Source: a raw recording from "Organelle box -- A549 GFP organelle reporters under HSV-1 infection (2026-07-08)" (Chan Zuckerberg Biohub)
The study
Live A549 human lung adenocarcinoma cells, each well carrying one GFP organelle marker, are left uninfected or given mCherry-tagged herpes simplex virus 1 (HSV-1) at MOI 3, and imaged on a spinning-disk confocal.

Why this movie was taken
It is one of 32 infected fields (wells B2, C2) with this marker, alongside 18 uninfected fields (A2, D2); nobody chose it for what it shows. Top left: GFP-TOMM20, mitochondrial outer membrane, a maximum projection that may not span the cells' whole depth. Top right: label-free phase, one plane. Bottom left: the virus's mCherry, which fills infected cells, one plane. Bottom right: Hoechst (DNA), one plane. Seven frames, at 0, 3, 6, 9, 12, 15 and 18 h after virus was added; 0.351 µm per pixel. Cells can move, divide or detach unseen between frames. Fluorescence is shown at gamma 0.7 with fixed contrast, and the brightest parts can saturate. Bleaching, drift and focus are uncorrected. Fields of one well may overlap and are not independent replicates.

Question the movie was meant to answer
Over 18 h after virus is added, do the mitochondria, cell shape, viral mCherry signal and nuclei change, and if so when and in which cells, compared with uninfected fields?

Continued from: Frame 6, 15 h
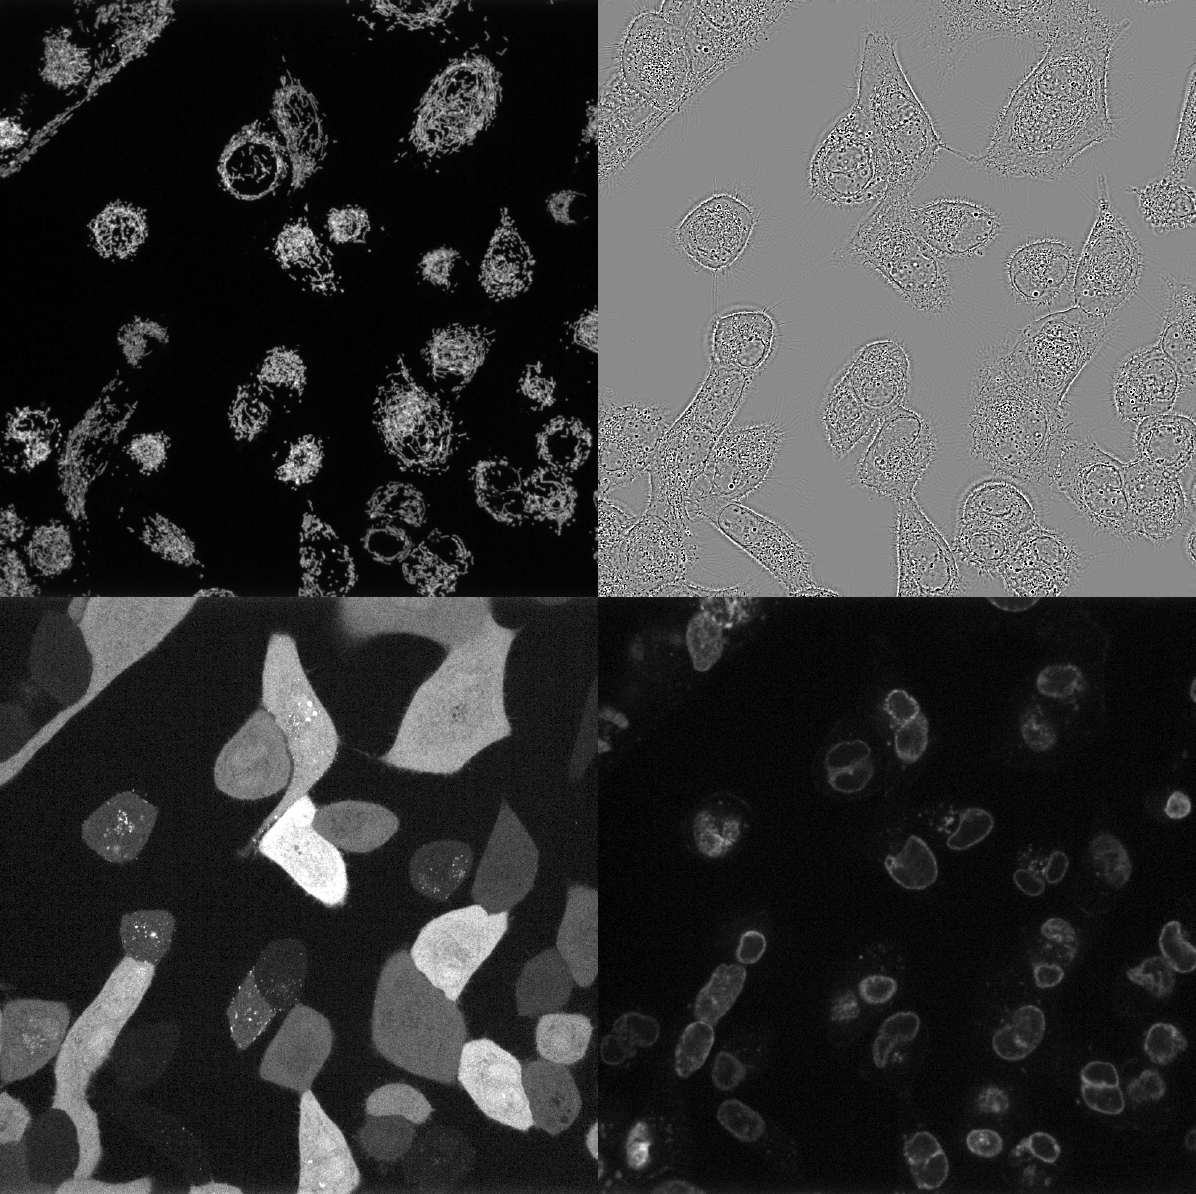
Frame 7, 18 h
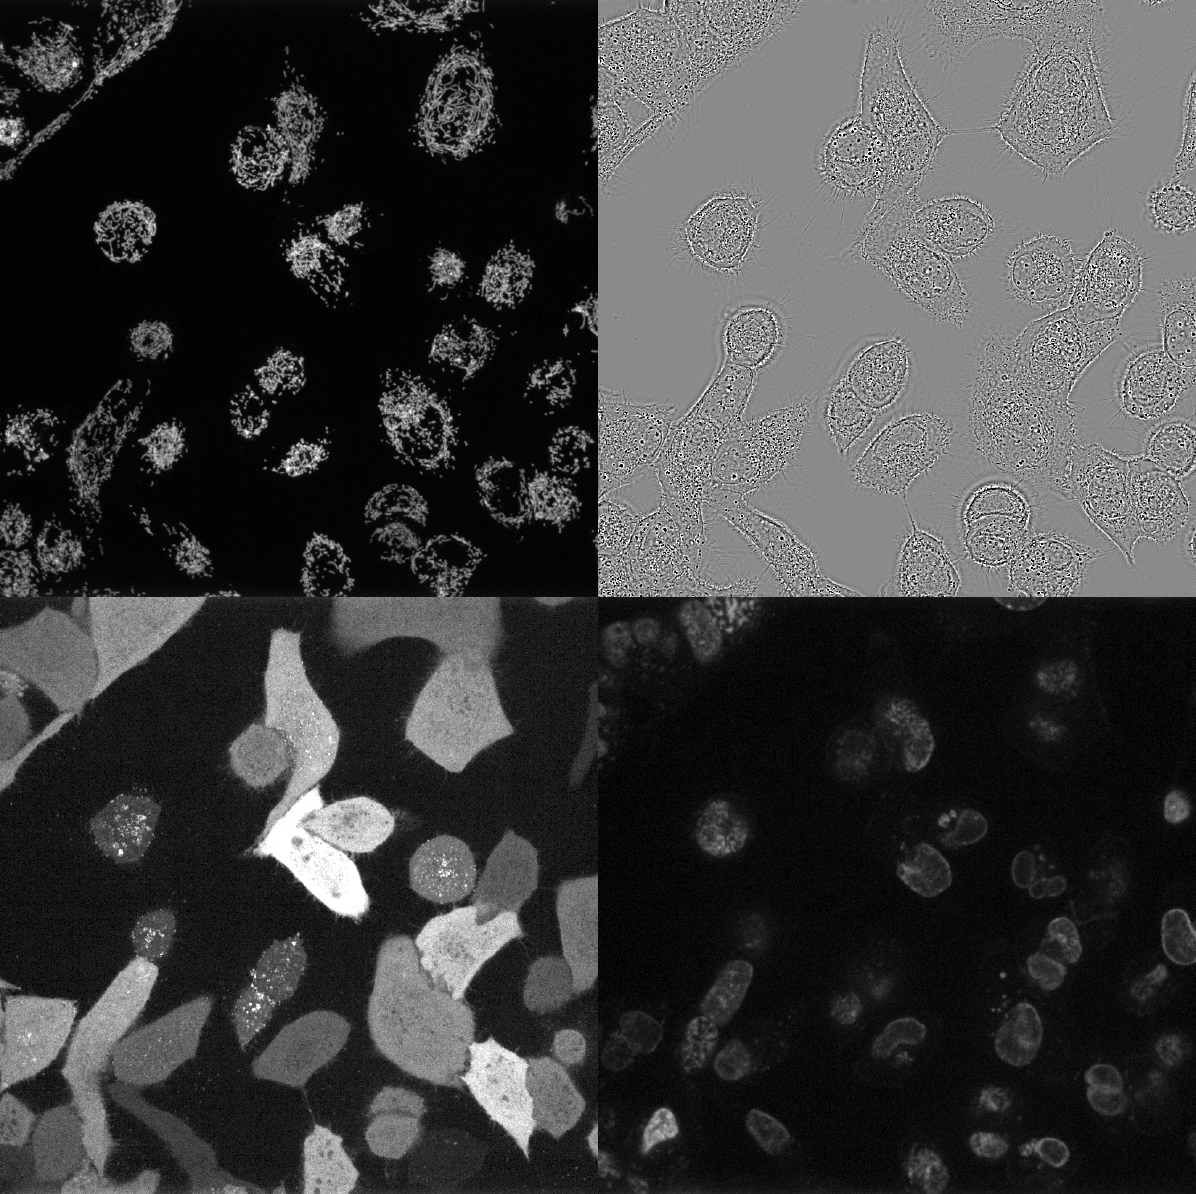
Viral gene expression is still recruiting latecomers at 18 h: the dim cell beside the long strap-shaped reporter now fills with mCherry, and the oval cell touching the brightest reporter roughly doubles. Several early starters, including the double-nucleus and spindle cells, have levelled off. Dark gaps in several bright cells could be vacuoles or other reporter-excluding structures.

Puncta build up in the isolated early reporter, whose tether is no longer visible, and in the central pair, but the spindle cell's large cluster gives way to smaller scattered spots, so inward gathering is not universal. Its bridge to the large neighbour no longer carries detectable mCherry, yet a fine thread still joins the two cells in phase. The neighbour has drawn in its corner, leaving retraction fibres.

Mitochondria tip toward fission in many cells: connected pieces are the shortest of the series, slightly shorter than in uninfected cells. The early double-nucleus reporter contracts and its ring becomes short, crowded pieces, while the large binucleate cell keeps long tubules.

Many Hoechst rims become mottled or faint. The plane probably cuts nearer the nuclear surface, since rims in two other infected fields become clearer over the same interval; recovery is not shown. Most cells remain attached, without clear mass lysis.

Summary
HSV-1 turns the nucleus into a site for copying viral genomes, while the cell's adhesions and mitochondria adjust around it. At 0–3 h no cell reported viral gene expression, yet by 3 h many mitochondria were longer threads. By 6 h only a few cells faintly made mCherry, but retraction had spread well beyond them, drawing mitochondria into cages around nuclei. More than a dozen cells expressed mCherry at 9 h and nearly all by 15 h, with latecomers still brightening at 18 h. Cell cover fell from about 81% to 63% of the field by 9 h and then held steady, as some cells respread and others drew in.

Chromatin moved to nuclear rims, first in the tethered early reporter at 9 h and widely by 15 h. This fits replication compartments pushing host DNA outward (PMC6832731), although no viral DNA or protein was imaged there. Many mitochondria were short pieces by 15–18 h, but the large binucleate cell kept tubules, and the tethered cell, fragmented at 9 h, again showed curved threads at 18 h. Most cells stayed attached.

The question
All four features change, and three uninfected fields show that most of this is not ordinary culture behaviour. Viral mCherry is absent at 0 and 3 h, faint in a few cells at 6 h and widespread by 15 h; uninfected fields stay dark. Cells here retract between 3 and 9 h, many without detectable mCherry, whereas uninfected sheets spread from about 70% to 97% cover. Uninfected fields also show mitotic figures and gain nuclei, roughly one and a half times as many by 18 h, while this field shows no obvious mitosis and keeps about the same number. Nuclei go from evenly textured to rimmed (about half at 15 h, under a tenth in uninfected fields), many becoming mottled or faint by 18 h. Hoechst also fades in uninfected cells, so bleaching explains part of the dimming. Mitochondria lengthen at 3–6 h, a change seen in three infected fields but not in the uninfected ones, then shorten by 15–18 h, ending only slightly shorter than uninfected mitochondria and without tracking reporter brightness. Infected and uninfected cells sat in different wells, fields may overlap, and three-hour gaps limit timing and cell identity.

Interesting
1. Reporter puncta are prominent in several cells with weak diffuse mCherry, notably the tethered cell and central pair. Lysosomal capture could concentrate acid-resistant mCherry while viral output stays restrained; aggregation is an alternative. The pattern is clear, its cause uncertain. Test with LAMP1 and LC3 markers, lysosome inhibition, and viral genome counts in the same cells.

2. Retraction and mitochondrial lengthening precede detectable reporter in many cells. Incoming virus or early viral proteins might weaken adhesion and shift fusion before mCherry matures; the uninfected fields argue against imaging stress. I am fairly sure of the order and of the link to infected wells, less so of the mechanism. Test with UV-inactivated virus, denser imaging, and paxillin and myosin reporters.

3. Some nuclei become dim chambers divided by a Hoechst-rich septum. In a wedge-shaped reporter at the lower edge, a single oval nucleus divides this way by 12–15 h, so separate replication compartments may squeeze chromatin between them. In others the division came first: the early double-nucleus reporter already had two nuclei, and another septate nucleus was cleft by 3 h. Confidence is moderate for the pattern, low for mechanism. Test with ICP8 and lamin imaged in three dimensions, with and without a viral polymerase inhibitor.

